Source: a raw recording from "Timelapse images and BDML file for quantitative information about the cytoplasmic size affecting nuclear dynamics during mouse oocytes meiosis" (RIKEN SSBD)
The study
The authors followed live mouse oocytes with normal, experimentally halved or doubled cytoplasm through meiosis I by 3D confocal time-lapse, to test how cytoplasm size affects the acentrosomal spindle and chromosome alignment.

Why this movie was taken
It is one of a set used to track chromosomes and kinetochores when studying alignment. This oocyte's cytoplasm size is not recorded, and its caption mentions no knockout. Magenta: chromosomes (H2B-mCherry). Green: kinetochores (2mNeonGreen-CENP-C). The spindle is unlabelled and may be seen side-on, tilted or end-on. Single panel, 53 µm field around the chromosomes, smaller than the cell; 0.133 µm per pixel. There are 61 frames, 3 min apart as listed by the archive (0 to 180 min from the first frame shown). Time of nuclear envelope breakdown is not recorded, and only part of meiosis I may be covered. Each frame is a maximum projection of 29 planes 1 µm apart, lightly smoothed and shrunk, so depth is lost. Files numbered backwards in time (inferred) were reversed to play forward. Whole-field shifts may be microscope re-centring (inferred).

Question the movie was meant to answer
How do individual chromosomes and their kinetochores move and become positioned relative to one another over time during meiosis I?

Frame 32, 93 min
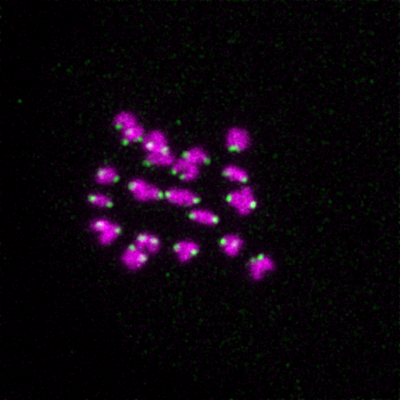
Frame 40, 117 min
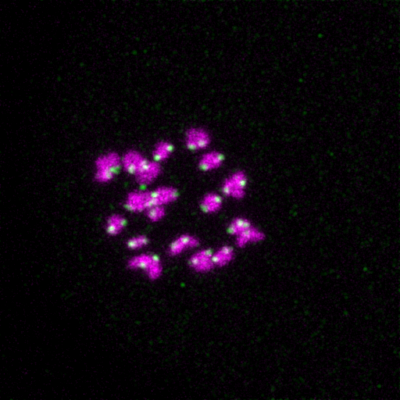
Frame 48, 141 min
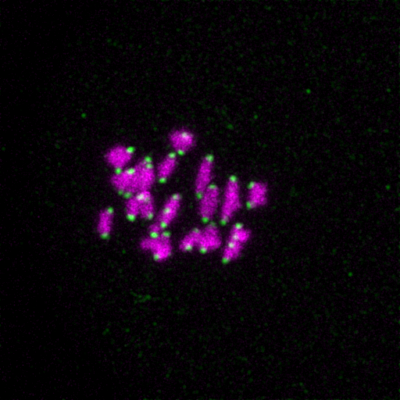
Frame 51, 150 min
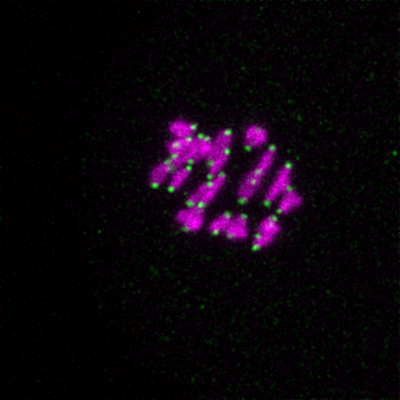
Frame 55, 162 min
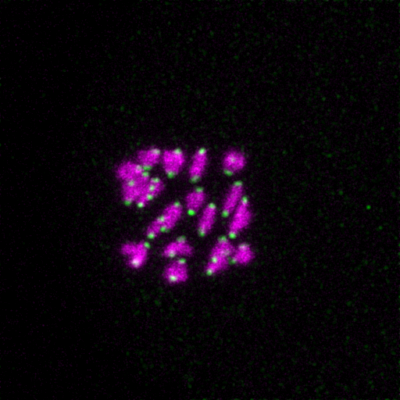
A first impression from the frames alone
CENP-C pairs lengthen together in one 3-min interval while bivalents hardly change relative position. Frames: from 123 to 126 min, the CENP-C separation in at least three right-hand or central bivalents rises from roughly 2-2.5 to about 3.7 µm, and an upper one gains less. After removing one shared shift, I estimate that matched bivalents stay within about 1-1.5 µm of their previous layout. Inference: tilt of a rigid spindle large enough to lengthen the pairs this much should also move bivalents at different depths by several µm along the axis, unless all lie at nearly one depth. Small displacements therefore favour bivalents turning or stretching in place, as if opposing pull rose across the array at once. This weakens the tilt reading in notes 11-12. Possible causes are a second pole becoming mechanically effective or a global rise in kinetochore-fibre force.

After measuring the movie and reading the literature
Tilting view may make kinetochore pairs look longer
In one mouse egg, all 12 chromosome pairs that could be followed look longer between 123 and 126 minutes, but most had looked about that long half an hour earlier, so a change of viewing angle in a flattened image is the likelier cause than a sudden pull, though not proven.

The test that would decide this, the 3D distance between paired kinetochores, could not be run because only flattened images are available. What follows separates what is seen from what is inferred.

Seen. In meiosis I each homologous pair is pulled towards opposite poles, and kinetochore separation reports the stretch. In one oocyte, 12 of about 20 bivalents have legible pairs from frame 42 to 43. All 12 lengthen, by 0.82 um on average; the steps just before average -0.22 to +0.28 um. The centres of those 12 stay within 1.43 um of their shifted layout. The first reader's measurement therefore holds, although crowded bivalents were not covered and may have moved 2-3 um (tentative).

Not supported is the step from small displacements to turning or stretching in place. Near an end-on view, apparent length rises steeply with tilt. About 13-18 degrees is enough if true length is up to 1.25 times each pair's largest apparent length, and this need move centres only 1-1.5 um if depth spread equals in-plane spread, which is assumed.

The main evidence for a viewing effect is history. Of 10 bivalents followed back to frames 28-35, 7 had already looked as long as at frame 43, an eighth came within 0.04 um and two had not. B, for example, was 4.6 um at frame 28, 2.4 at frame 42 and 3.8 at frame 43. Noise inflates such maxima, and only 1 of 10 passes if earlier medians are used. Real relaxation and re-stretching would look the same. In 1 of 3 other movies an end-on turn visibly shortens the pairs and length partly recovers later; the tracked step itself was tested in none of them.

Several measurements do not help tilt. Centres move directionally at this step (p=0.024), but also at 40-41 without lengthening (p=0.017), and the direction is 29 degrees from that of lengthening. Array shrinkage is no greater than at 44-45. A rigid fit needs bivalents of 7-9.5 um and predicts held-out pairs worse than flat stretching (0.31 against 0.25 um), though centres better (0.70 against 0.78). A and B later reach 5.2 and 5.9 um, so gradual stretching probably continues.

The nearest opened paper, PMC12457643, describes bivalent stretching as the spindle elongates, staggered by position. Only an array-wide 3-min step would be new, and it is not established. The likely source paper could not be read.

Verdict: the image change is real; projection could have produced it, and tilt is the likelier main cause at about 60%. Joined segments remain a small untested risk.

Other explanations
1. Real stretch across the array in 3 min, including pairs that relaxed after frame 30 and were pulled again. For: 12 of 12 lengthen; flat stretch model predicts held-out pairs better; E and H exceed earlier values. Against: 7 of 10 had looked that long before; it would need a shared earlier relaxation. About 0.15 as main cause.
2. Tilt and stretch of similar size. For: two-way model result; later lengths of A and B. Against: cannot be divided without depth. About 0.15.
3. Bivalents turning into the image plane one by one in a fixed array. For: small centre shifts of the 12. Against: all 12 turn alike, as a shared rotation gives. About 0.05.
4. Splice, missing time, focus or mispairing. Against: no repeated frame or brightness break; pairs followed by eye. A hidden join between deposited segments cannot be excluded. About 0.05.

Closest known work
Nearest opened: PMC12457643 (passages), Kif11-haploinsufficient mouse oocytes. Same: homologous kinetochore pairs lengthen as the acentrosomal spindle elongates; it credits chromosome stretching to Schuh and Ellenberg 2007 and Kitajima 2011, and earlier stretching of inner chromosomes to Takenouchi 2024. Differs: gradual and position-dependent in the passages read; no array-wide 3-min step. What would be left as new is only such a step, and it is not established here.
PMC7253481 (opened, term search only) and PMC12214816 (opened, term search only): the searched terms hit only reference titles.
PMC6063951 (not opened; abstract opening): individual bivalents rotate in prometaphase in mouse oocytes; not a shared tilt.
Kitajima 2011, Takenouchi 2024 and Kyogoku 2017 were not opened.

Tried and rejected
Directional centre movement and array shrinkage, first taken as support for tilt, were rejected as evidence after the same test on all 11 intervals showed similar values without lengthening. Rigid structure-from-motion: mixed result, implausible lengths. Separate rotations for centres and pairs: held-out centres worse, 0.94 um, tilts disagree. Cross-step correlation: inconsistent. Automatic pairing: noisy when crowded, trends only. Duplicate frames and brightness break: none found; this does not exclude a hidden join.

